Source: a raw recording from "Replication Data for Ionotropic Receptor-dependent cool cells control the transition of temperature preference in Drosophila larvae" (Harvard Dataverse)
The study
The authors ask whether cool-sensing neurons contribute to the change in temperature preference between early and late third-instar Drosophila larvae. They study the dorsal organ cool cells (DOCCs), three sensory neurons per side, each with a cell body and a "dendrite bulb".

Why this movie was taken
It is one of 21 confocal recordings made to follow DOCC calcium at 72 and 120 h after egg laying under the same nominal temperature cycles. This one shows the head of a live 120 h (late third-instar) larva, Ir21a-Gal4;UAS-GCaMP6m, held in PBS between slide and coverslip. Grey is GCaMP6m fluorescence (brighter = more calcium) plus background, probably autofluorescence. Structures are not labelled, and not all DOCCs need be in view. Single panel; each frame is a maximum projection of a z-stack; 0.298 µm/pixel; 87 frames, 2.36 s apart, 0 to 203.1 s. Nominal protocol: about 26 °C for 0-30 s, cooling towards 14 °C at 30-60, 90-120 and 150-180 s (about frames 14-27, 40-52, 65-77), each followed by 30 s of rewarming. The actual temperature trace is unknown and may be offset by several seconds. Contrast is fixed for this movie alone; there is no motion correction, so movement or focus shifts can also change brightness.

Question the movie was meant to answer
Does fluorescence in the labelled cells change over the temperature cycles at this age, and if so where, when and how much?

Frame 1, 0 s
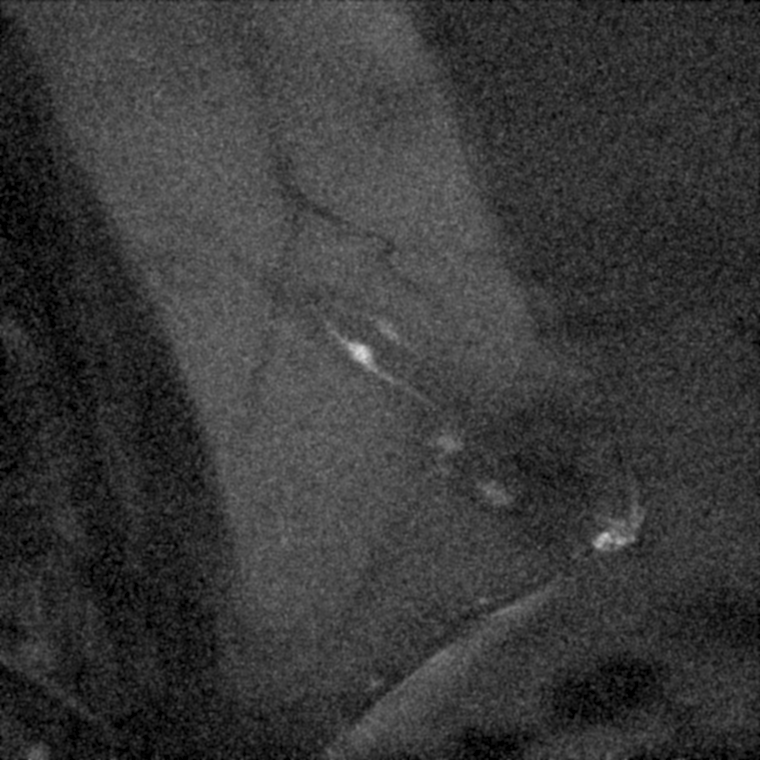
The dorsal organ cool cells are larval thermoreceptors: three bipolar neurons per side, each with a soma in the dorsal organ ganglion, an axon toward the brain and a dendrite that ends in a bulb near the head surface. In other work, they detect cooling through the ionotropic receptors Ir21a, Ir25a and Ir93a. Falling temperature depolarizes the cells and raises calcium, and warming lowers it. The three coolings from 26 toward 14 °C will test whether this response is present at 120 h, when larvae prefer cooler temperatures than they did earlier in the instar.

The larva is now in the nominal warm baseline. One spindle-shaped, GCaMP-positive structure with a thin process at each end stands out, probably a DOCC soma with its dendrite and axon. A dimmer neighbour beside it may be a second cell. Two faint patches lie further along the line of its process toward the head surface and could be dendrite bulbs or parts of other cells. The bright, curved structure beyond them, next to the cuticle edge, may be autofluorescent cuticle, so its brightness need not mean calcium. A single frame gives only a starting level: the spindle's brightness could reflect resting calcium, more reporter or better focus.

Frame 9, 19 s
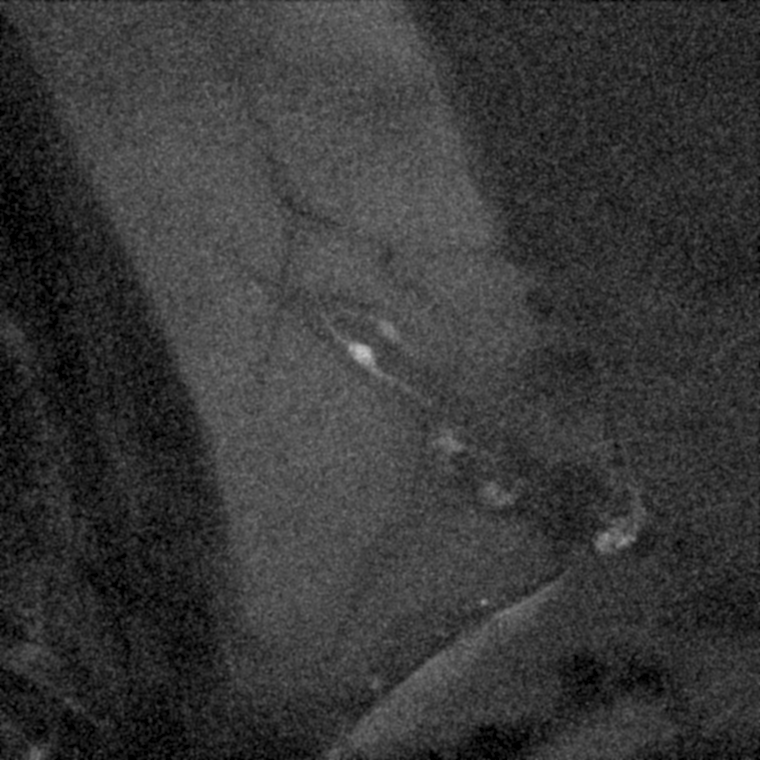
The cool cells stay at a low resting calcium level through this warm stretch, as expected before any cooling drives their receptors. The neighbour's signal is flat, while the brighter soma sags a little, losing roughly 15% of its signal above the tissue, mostly in the first 5 s. The cell may still be relaxing from whatever temperature change or handling came before recording, but the cuticle-edge structure dims over the same seconds, so a small focus shift could also explain it. The two patches toward the head surface remain dim and steady. The glow at rest may combine basal calcium with reporter abundance, so it does not by itself show that the neuron is firing.

The dimmer neighbour now looks more like a second neuron: a faint process arches from it toward the spindle's inner process, as if two axons were converging on the same nerve. It probably became easier to see through a slight shift in tissue or focus, because the dark branched lines nearby, perhaps tracheae, also change in outline. The curved structure at the cuticle edge changes shape and ends clearly dimmer, which the same shift could explain without any calcium change.

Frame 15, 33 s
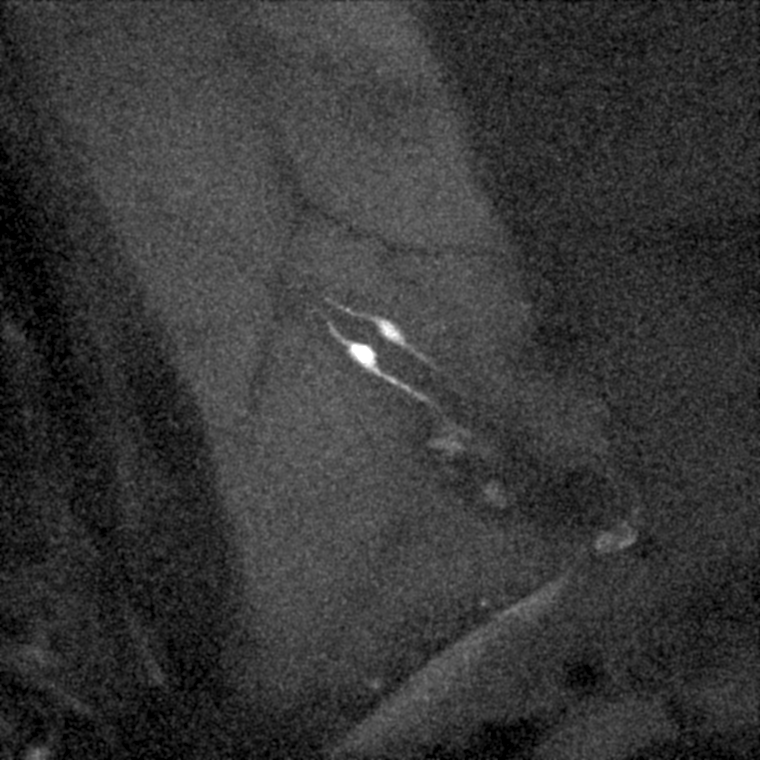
Both cool cells switch from rest to a strong calcium rise, right around the nominal start of cooling. They stay near baseline through 28 s. By 31 s the brighter soma has jumped, with its neighbour rising less; at 33 s the neighbour has climbed further. The surrounding tissue and the curved structure at the cuticle do not brighten with them, so a general focus or illumination change is unlikely.

The neighbour now shows a clear soma with a process at each end, confirming a second bipolar neuron. GCaMP6m brightens in somata, inner axons and proximal dendrites within a frame or two. Probably cooling gates the Ir receptors in the dendrites, and the depolarization spreads, opening voltage-gated calcium channels along the cell. A response this early would need only a small temperature drop, consistent with cells tuned to the change itself, though the real trace may be offset.

The two patches toward the head surface do not rise, which weakens the idea that they are responding dendrite bulbs.

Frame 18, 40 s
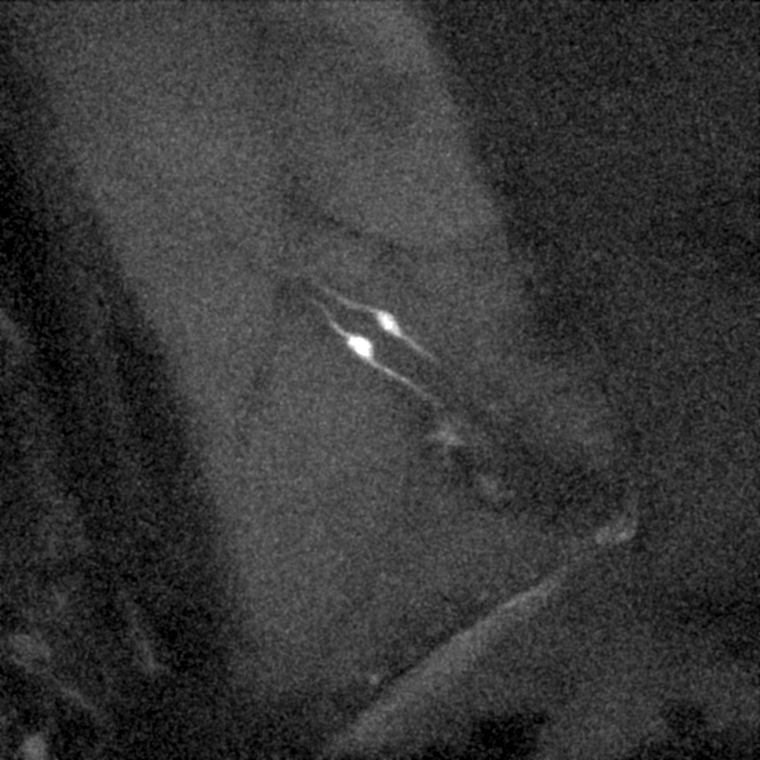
Both cool cells hold their high calcium through about 7 s of nominal cooling, so the fast onset has given way to a plateau. The brighter soma stays near the top of the display range, which could hide a further rise. Its neighbour is slower: it climbs again until about 35 s and then levels off near its own maximum. GCaMP6m signals typically decay within a second or a few in other neurons, so this persistence suggests continued calcium entry. Probably the Ir receptors keep the cells depolarized while temperature falls, with influx roughly balanced by pumping and buffering.

The inner axons stay lit and can be followed a little further as they converge, consistent with calcium remaining high along the path to the brain. The brighter cell's dendrite looks thinner and dimmer by 40 s, but nearby dark lines blur as the tissue shifts, so focus could explain this. The patches toward the head surface still show no sustained rise.

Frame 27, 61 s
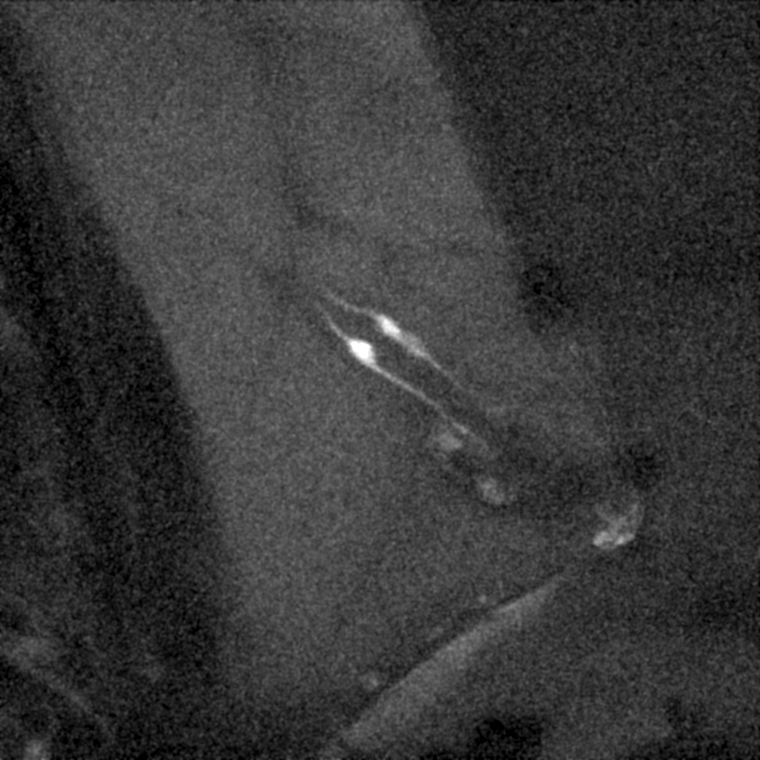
Both cool cells keep their calcium high for essentially the whole nominal cooling phase, about 30 s. The brighter soma stays at the top of the display range, hiding small changes; its neighbour peaks near 50 s and has faded slightly by 61 s. Sustained influx while temperature keeps falling would explain this, and any adaptation is too weak to return the cells to baseline. A lag in the real temperature could be why no clear warming-related fall shows yet.

A dim swelling just outward of the neighbour's soma has brightened gradually since about 40 s, well after both somata filled. It may be a third DOCC that responds more slowly, although tissue moving into focus could add to it.

The dendrites can now be followed much further toward the head surface. The brighter cell's dendrite runs past the nearer faint patch, making that patch less likely to be its terminal bulb. The patches and cuticle-edge structure sharpen or change shape at the same time, so a tissue or focus shift probably exposed these outer dendrites; it also supports focus as the cause of the dendrite's dimming at 40 s.

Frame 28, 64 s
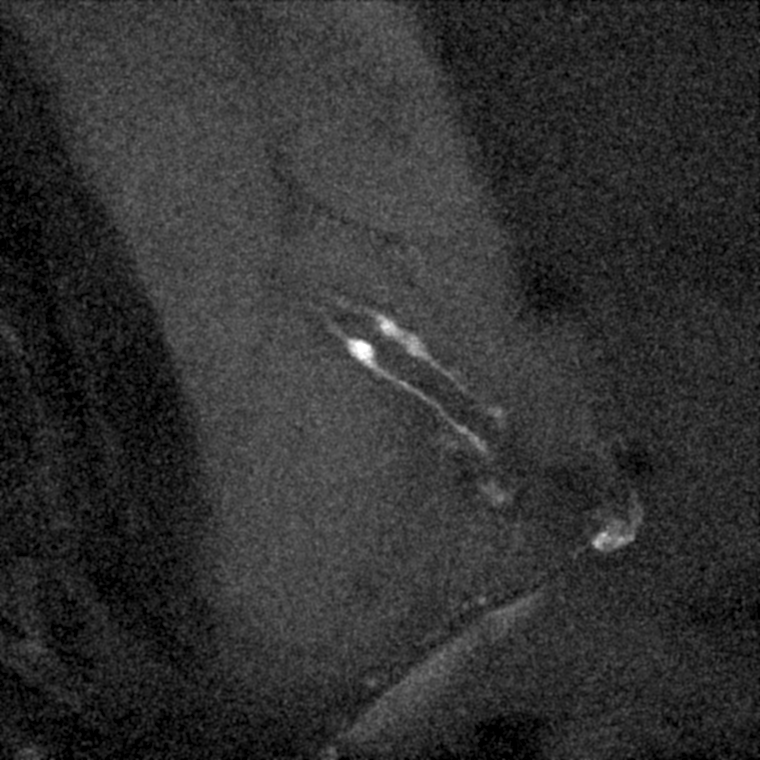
Both cool cells may be starting to lose calcium as nominal rewarming begins, but one frame interval cannot settle it. The brighter soma is slightly less saturated, its neighbour is dimmer, and both inner axons have faded. Closing of the cold-activated receptors on warming would let pumps clear calcium. However, the outer dendrites become clearer at the same time, while the dark, possibly tracheal lines sharpen and the cuticle-edge structure changes shape, so a tilt or focus shift probably explains much of the difference.

That shift reveals more anatomy. The neighbour's dendrite now leads toward a small swelling near the head surface, and the brighter cell's dendrite thickens at a similar level. These are better candidates for dendrite bulbs than the two earlier patches; the nearer patch fades as the dendrite beside it stays lit. The swelling just outward of the neighbour's soma is more distinct, keeping a third DOCC possible, although no separate axon is visible.

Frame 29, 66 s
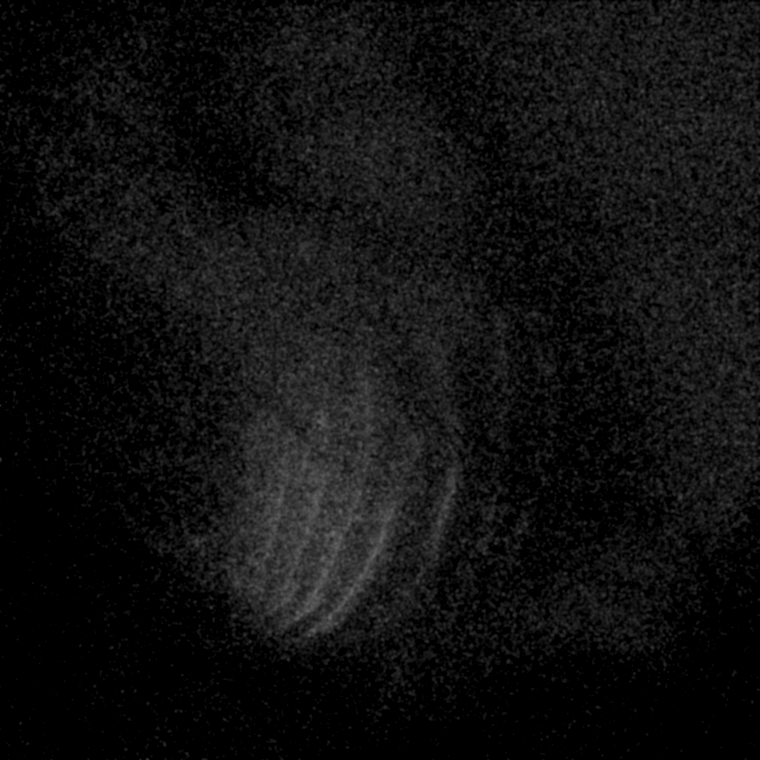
The cool cells' calcium cannot be read at 66 s, because the imaged volume no longer contains them. Within one 2.4 s frame both somata, axons and dendrites vanish, and so do the surrounding tissue glow and the cuticle-edge structure. Calcium clearance during rewarming could dim the neurons, but it would not erase their resting fluorescence or darken unlabelled tissue as well.

A set of curved, roughly parallel ridges appears instead. They are probably weakly autofluorescent cuticle, perhaps folds or oral ridges of the head surface, so they say nothing about DOCC activity. The larva may have contracted its body-wall muscles and retracted or rolled its head; an abrupt shift of stage or focus is equally possible from this frame alone. The small shifts seen up to 64 s may have been the start of the same displacement, which makes the apparent dimming of the cells then even weaker evidence for a warming response. Whether calcium falls on warming must wait until the cells return.

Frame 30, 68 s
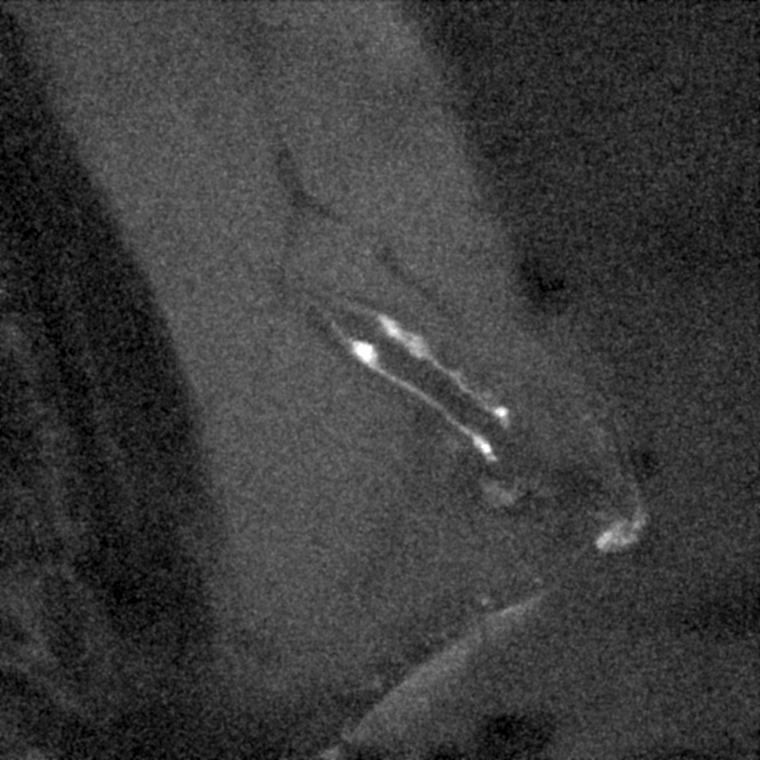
Both cool cells are back in view and still lit about 8 s into nominal rewarming, so calcium has not yet returned to rest. The brighter soma is at or near the top of the display range. Its neighbour is bright but no brighter than at 64 s and clearly below its plateau, so it may already be losing calcium. A lag in the real temperature or slow calcium clearance could explain why the signals persist. The inner axons are faint, but the changed focus prevents reading that as a calcium fall.

The dendrites now run unbroken from the somata to compact, bright endings, very probably the dendrite bulbs, where the cold-sensing receptors are concentrated and where cooling depolarizes the cell in other work (PMC5052030). Their brightness has no matching baseline, so it cannot be called a rise. The nearer patch has faded while the ending beside it is bright, and the farther patch lies beyond that ending, so neither is that cell's bulb. The swelling beside the neighbour's soma is brighter than before, and a faint second strand seems to part from the neighbour's dendrite, which favours a third DOCC.

The surrounding tissue and dark, possibly tracheal branches returned within one frame, which fits a brief head movement, though a stage or focus jump remains possible.

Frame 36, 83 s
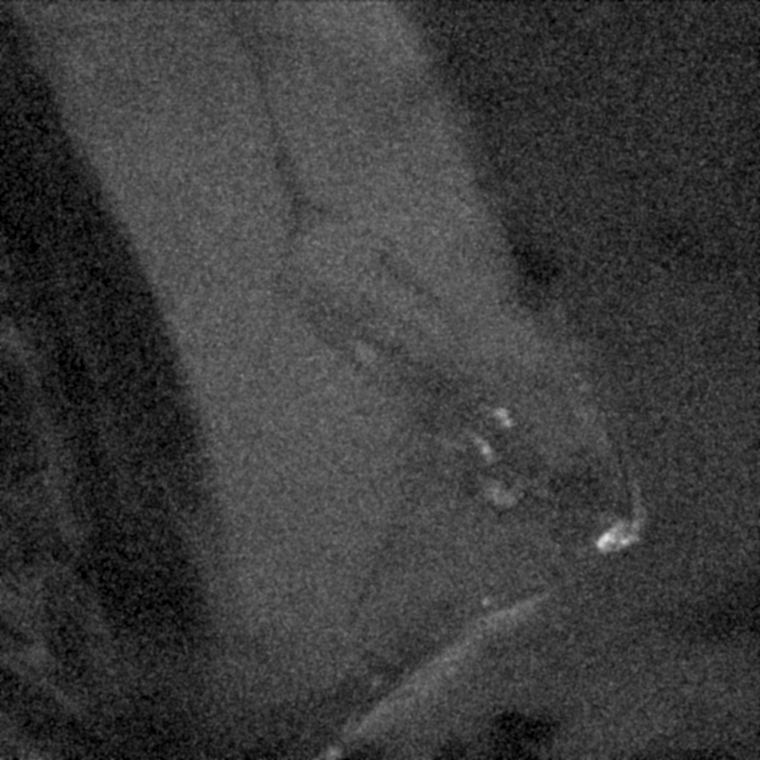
Both cool cells now lose calcium in the soma, giving the first convincing warming response. The neighbour leads: its soma is already falling at 71 s and nearly disappears by 76-78 s. The brighter soma reaches about half its signal near 77 s and is barely visible by 83 s; saturation may have hidden an earlier start. The surrounding tissue, faint patch and cuticle-edge structure do not fade and keep their position, so a focus shift is unlikely to explain the loss. Because the neighbour never regained its plateau after 64 s, part of its dimming then was probably real.

Warming probably closes the cold-activated receptors, and pumps then clear calcium. The 10 s or more after nominal rewarming could reflect temperature lag. The inner axons fade before the somata, whereas the bulbs outlast them: the brighter cell's bulb reaches half about 3-4 s after its soma, and the neighbour's about 10 s after. The thin dendrite of the brighter cell sinks into the background while its soma still glows. Residual receptor-driven influx, slower clearance or dense reporter in the bulbs could explain their persistence. The brighter soma now seems dimmer than at the warm start, possibly because warming suppresses the cell below rest, though the changed focus prevents a direct comparison.

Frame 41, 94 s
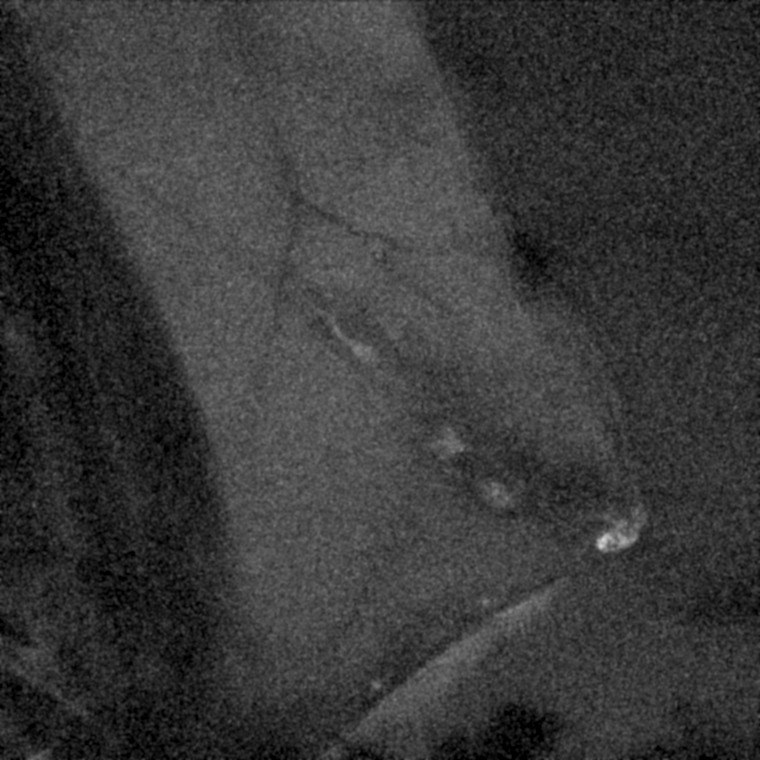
Both cool cells finish the warming phase with little calcium signal, and the brighter one may be starting its second response by 94 s. Its soma stays barely visible through 92 s, then it and its inner axon brighten within one frame, about 4 s after nominal cooling resumes. The faint patches hardly change in that step, which favours renewed calcium entry through the cooling pathway. However, the dark, possibly tracheal branches sharpen as the tissue shifts, and the neighbour's soma has not clearly risen, so one frame cannot settle it.

The bulbs dim further by 87 s, probably as the last calcium clears. Their disappearance at 90-94 s is less informative: the nearer patch reappears as they go, so the focal depth is probably moving back toward that of the opening frames. At 90-92 s the brighter soma still looks weaker than it did at the start, even with both patches in view. That keeps suppression below rest possible, but the shift is still under way.

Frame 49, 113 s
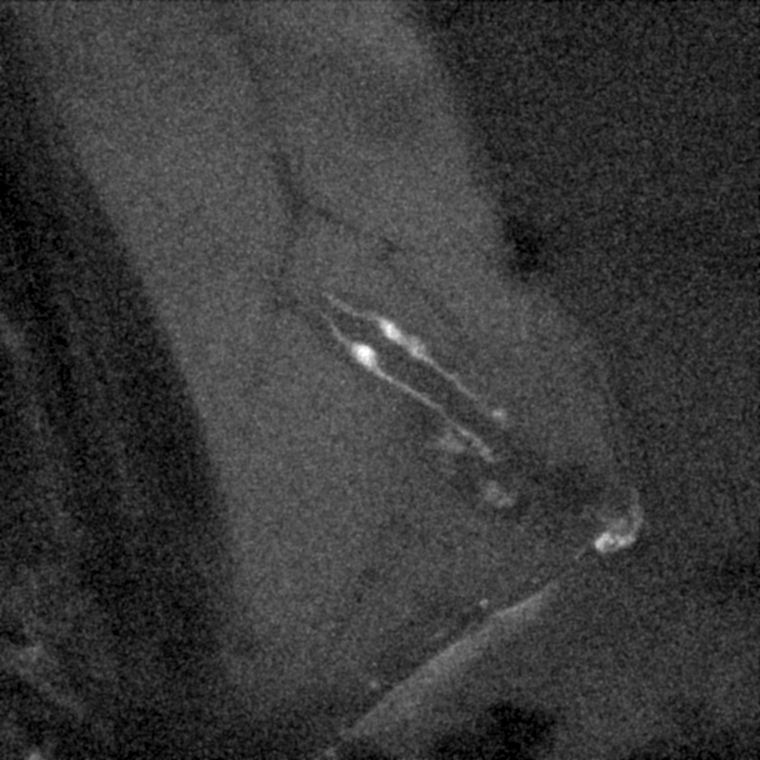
Both cool cells mount a second strong calcium response as nominal cooling resumes, confirming that the rise suspected at 94 s was real. The brighter cell's soma and dendrite light up by 97 s, while its neighbour shows little beyond a faint axon; the neighbour's soma is strongly lit by 99 s and near its plateau by 102 s. In each cell the inner axon brightens before the soma, perhaps because a thin process fills faster or because firing opens calcium channels there first, though the different depths are also scanned at slightly different moments. The order of the two cells repeats the first cycle, which suggests a stable difference, perhaps in cooling threshold or receptor level. The neighbour then holds steady to 113 s, below its first plateau, while the brighter soma sags slightly, a hint of adaptation. The patches and cuticle-edge structure barely change during the rise, so focus cannot explain it, and the brighter soma's low signal before it was probably truly low calcium.

The swelling outward of the neighbour's soma starts to brighten at about 102 s and is bright by 104-106 s, roughly 4 s behind the neighbour and after the dendrite running past it was lit. That delay favours a third DOCC. In other work each dorsal organ has two fast A-type DOCCs and one slower B-type, which lies furthest forward and has a shorter dendrite (PMC11459462); the swelling's place and timing fit the B-type. The bulb-like ending on the neighbour's side emerges at 106-111 s.

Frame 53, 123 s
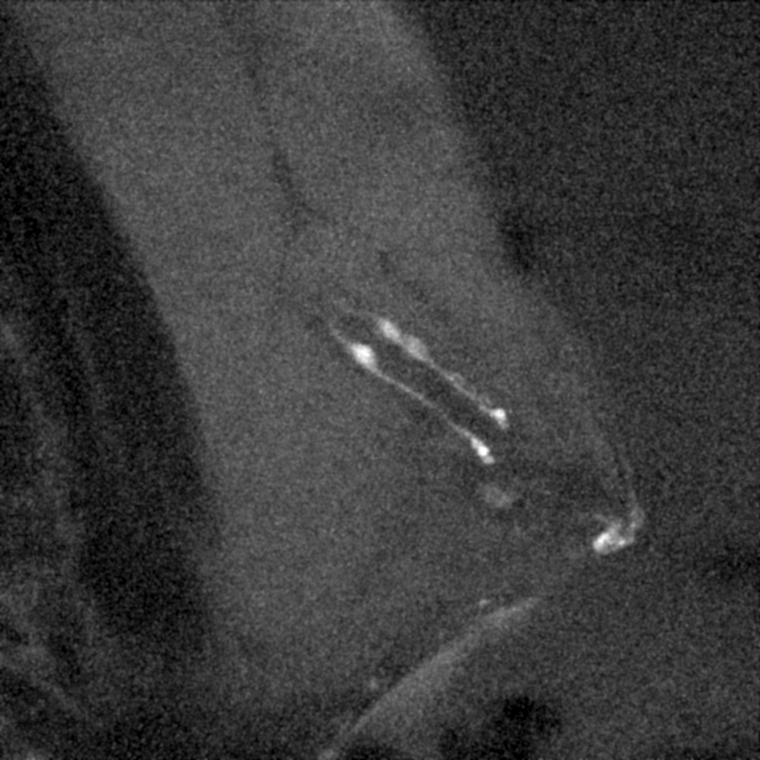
Both cool cells keep their calcium high through the rest of the second nominal cooling and about 3 s into rewarming, repeating the sustained plateau of the first cycle. The brighter soma stays strongly lit to 123 s. Its neighbour's soma and the inner axons look dimmer at 120-123 s, but this cannot yet be called calcium clearance.

Both dendrite bulbs become compact and bright at 120 s and brighter still by 123 s, while the nearer patch fades and then disappears. The same exchange accompanied rewarming near 64-68 s and reversed around 90-94 s, so a focus shift probably exposes the bulbs. Its recurrence suggests that heating and cooling move the preparation, making a random larval movement less likely. If so, the temperature reverses close to the nominal time, and slow clearance or lingering influx may explain more of the earlier delay in calcium loss than I suggested.

The swelling outward of the neighbour's soma is now broader and more distinct, keeping a third DOCC plausible.

